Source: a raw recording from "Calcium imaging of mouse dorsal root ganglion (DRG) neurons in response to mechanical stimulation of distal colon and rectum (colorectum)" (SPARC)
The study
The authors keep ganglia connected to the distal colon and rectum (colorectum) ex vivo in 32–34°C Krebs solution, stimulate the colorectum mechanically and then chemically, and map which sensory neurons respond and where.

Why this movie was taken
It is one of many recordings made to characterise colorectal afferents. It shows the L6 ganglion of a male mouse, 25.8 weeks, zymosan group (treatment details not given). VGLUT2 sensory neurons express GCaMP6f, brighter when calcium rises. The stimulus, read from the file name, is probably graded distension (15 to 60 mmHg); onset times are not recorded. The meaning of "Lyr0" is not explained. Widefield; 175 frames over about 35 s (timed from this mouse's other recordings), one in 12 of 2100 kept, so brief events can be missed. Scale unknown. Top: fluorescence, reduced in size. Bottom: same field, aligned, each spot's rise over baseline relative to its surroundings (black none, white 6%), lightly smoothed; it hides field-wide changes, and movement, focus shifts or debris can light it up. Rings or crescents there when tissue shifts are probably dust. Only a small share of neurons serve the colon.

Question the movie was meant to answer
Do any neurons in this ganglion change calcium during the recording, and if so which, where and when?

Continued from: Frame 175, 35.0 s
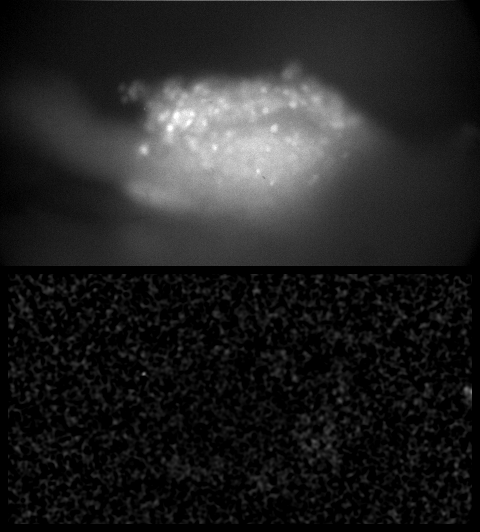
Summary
Sensory neurons in this L6 ganglion send axons to peripheral targets. Spikes reaching a soma can open calcium channels, and GCaMP6f reports the calcium entry. Most of the ganglion showed no convincing response, while a few neurons on its right side brightened in repeated episodes. The tissue was displaced four times, from about 4.9, 11.4, 17.9 and 24.4 s, each time for about 4.9 s with some 1.6 s at rest between. This matches a published protocol for this preparation, with 5 s steps at 15, 30, 45 and 60 mmHg (PMC6513768), so distension steps probably both tugged the ganglion and drove the cells. In the first step the shoulder neuron held a plateau, an upper-edge neuron responded briefly (5.0–6.8 s) and the cell touching the shoulder neuron gave small bursts. The second added two low-flank neurons, a short burst in the outer trailing cell and repeated bursts in the touching cell. The third and fourth recruited all five right-sided cells, and the touching cell peaked highest in the fourth, about a fifth above its starting brightness. Signals mostly fell within 1–2 s of each step's end, and no fifth episode followed. A low spot (to about 11 s) and an upper-margin cell (4.6 and 34.4 s) flashed outside the step timing.

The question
Yes, probably. Four right-sided neurons change calcium convincingly: the touching cell, the outer trailing cell and two low-flank cells. They are clearest at 18.5–22.9 s and 25.3–29.0 s, when they follow separate time courses while the tissue is steady; the stronger flank cell is also clear at 12.7–16.1 s. The shoulder signal is likely: it is broad, but it takes about 1 s to fall after tissue shifts that take one or two frames, and its site stayed dark at 31–33 s in nearly the tissue position of the third episode. In another recording of this ganglion, during mucosal flow, all five sites also brightened although the tissue moved with a different rhythm. The upper-edge cell is probable, because a second distension recording shows it responding to the first step only. The low spot and the upper-margin cell probably fire independently of the steps. Step locking makes distension the likely cause and colorectal input likely, but pressure was not recorded and the tissue shifts are only a stand-in for it.

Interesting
1. Recruitment and size grew over the four steps. The touching cell rose by roughly 3, 5, 12 and 20%, while the stronger flank cell was already near its maximum in the second. Rising pressure recruiting higher-threshold afferents could explain this; sensitisation by repetition could too. Confidence is moderate for the pattern and low for the cause. Synchronised pressure records, with steps given in random order and then repeated at one pressure, would separate the two.

2. Neighbouring neurons coded the same step differently. The touching cell fired in bouts (near 13.5, 14.7 and 16.1 s, and again near 19.5 and 22.5 s), the outer trailing cell gave short bursts until the last step, and the stronger flank cell held a plateau. They may end in different layers or differ in adaptation. Confidence is high that the courses differ, low on why. Full-rate imaging with single-axon recording, plus fixed electrical spike trains to compare clearance, would test this.

3. The upper-edge neuron responded only to the first, presumably weakest, step and decayed within about 2 s. It may detect the first stretch or onset and then become refractory, or its ending may be unloaded at later steps. Confidence is moderate for the response and low for the mechanism. Repeating one low step after different rest periods would test recovery, and a calcium-insensitive reference fluorophore would correct for movement.

